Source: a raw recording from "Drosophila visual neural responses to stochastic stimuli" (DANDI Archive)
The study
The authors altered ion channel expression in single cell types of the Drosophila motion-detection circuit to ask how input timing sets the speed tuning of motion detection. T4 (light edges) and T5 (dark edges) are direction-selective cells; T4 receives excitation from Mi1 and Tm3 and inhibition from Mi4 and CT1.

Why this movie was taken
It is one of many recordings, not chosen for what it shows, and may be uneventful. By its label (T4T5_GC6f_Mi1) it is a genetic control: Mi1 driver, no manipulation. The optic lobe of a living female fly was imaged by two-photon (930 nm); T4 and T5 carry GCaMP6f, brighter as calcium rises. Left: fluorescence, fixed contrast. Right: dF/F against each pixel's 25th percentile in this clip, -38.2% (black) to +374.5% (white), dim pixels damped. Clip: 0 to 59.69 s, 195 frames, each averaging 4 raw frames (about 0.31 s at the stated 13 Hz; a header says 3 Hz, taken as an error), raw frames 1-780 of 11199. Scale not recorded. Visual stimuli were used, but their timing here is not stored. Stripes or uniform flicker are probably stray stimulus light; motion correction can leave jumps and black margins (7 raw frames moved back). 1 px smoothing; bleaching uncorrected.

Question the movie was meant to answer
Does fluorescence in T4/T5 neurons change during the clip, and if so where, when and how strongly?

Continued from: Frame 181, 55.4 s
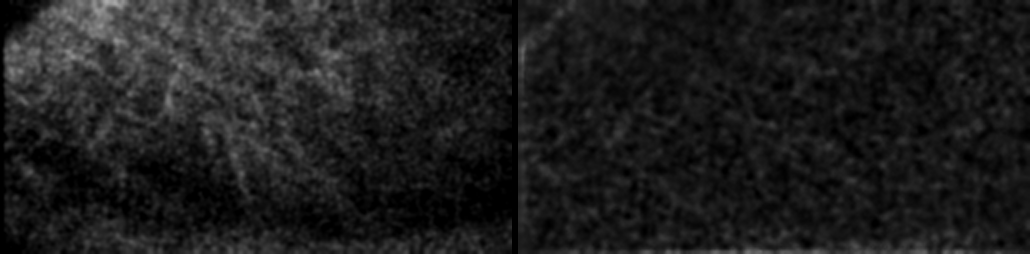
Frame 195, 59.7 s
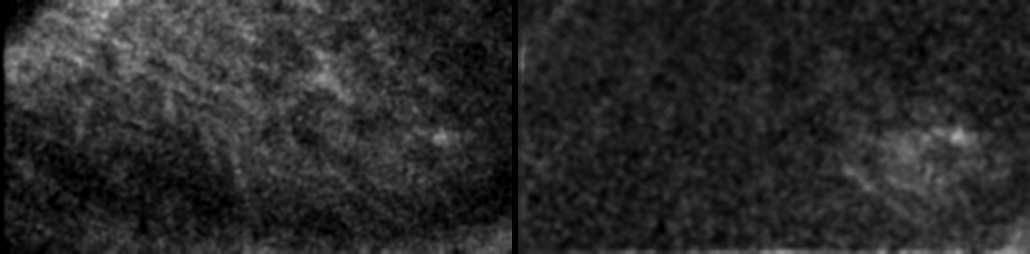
A local group of T4/T5 processes brightens at the dim end of the neuropil just as the clip ends, and it repeats an earlier response. The region is near baseline at 59.1 s, about 25% dF/F at 59.4 s and 60% at 59.7 s, with a brighter bouton-like spot and short oblique strands, while most other neuropil stays quiet.

The lower corner of the strip rises too, as at 11.7 s. The two patterns match more closely than any other pair involving this frame, and they lie 48.0 s apart. Earlier steps repeat as well: steep segments at the upper edge reach about 40–45% at 56.6–57.2 s, as weaker ones did around 9–10 s, and a bent fibre and a strand appear briefly at 59.1 s. In three of four other control flies the activity also repeats best after 48.0 s. A looping visual stimulus explains this far better than movement, which would not keep the same schedule in different animals. No decay can be followed before the clip stops.

Overall, T4/T5 fluorescence changes strongly, in brief local transients that sweep across the neuropil and are probably driven by moving edges.

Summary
T4 and T5 neurons compute motion direction. From other work, each T4 dendrite combines fast excitation (Mi1, Tm3) with slower inhibition (Mi4, CT1), so preferred motion depolarizes it and admits calcium; T5 does the same for dark edges. GCaMP6f reports that calcium.

Between responses most of the T4/T5 neuropil stayed near baseline. Weak strands rose and fell in the first 4 s. Four sweeps then crossed the tissue. At 11.7–14.8 s steep fibres, bright lobed bodies and the strip across the gap lit in order from the dim end outward, and at 32–35.7 s much the same places lit in reverse. At 23.4–24.9 s shallow fibres and the outer lobed mass lit in order toward the upper edge, and at 45.5–47.4 s they too lit in reverse. Individual sites typically rose and halved within about a second. Smaller, place-keeping responses came at 17.8–18.2 s, 35–40.6 s and 48.9 s. At 59.7 s the pattern of 11.7 s returned, 48.0 s later.

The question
Answered for whether, where, when and how strongly. Fluorescence rises locally during each sweep, typically to 60–150% dF/F averaged over a small region and to about 260% in the brightest bodies (12.6 s), with saturated spots. The 0.0 s frame shows the quiet state, 12.3 s and 34.2 s the strongest responses, and 24.0 s and 46.8 s the shallow set. Calcium is the best explanation: the order is matched in two separate compartments, it reverses, sites fade in place, inactive tissue is unchanged, and other control flies are active at the same clip times. Small image offsets, mostly under 2% of the width, and diffuse stray light add to the picture but do not create the sweeps. The responses are almost certainly visual. Stimulus direction and speed are not stored, so direction and speed tuning cannot be judged.

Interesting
1. The sweeps probably follow a looping set of light and dark edges, first in one direction and then in the opposite one. This fly's activity tracks the average of four other control flies (correlation 0.67, at most 0.30 when shifted in time), and three of those flies also repeat best after 48.0 s. My confidence is high for a shared stimulus and moderate for the edge polarity, which I infer from background light in other flies. The stimulus log would settle it.

2. The two fibre sets may be T4 and T5. The strip reaches about 85% and 60% in the first and third sweeps but stays under 30% in the other two; the outer mass does the opposite, at about 110% and 140% against 20%. The strip could be medulla layer 10, the mass lobula layer 1, and the shared cluster the lobula plate, where both cell types end (PMC6797552). My confidence is moderate. Imaging with T4-only and T5-only drivers would test it.

3. One cluster outlasts the edges. It responds in the first three sweeps, rises at 18 s with a few scattered processes, and stays active until 40.6 s. Continued visual drive or repeated spontaneous depolarization could do this; my confidence in either is low. Recording the same cells in darkness and during known stimuli would separate them.

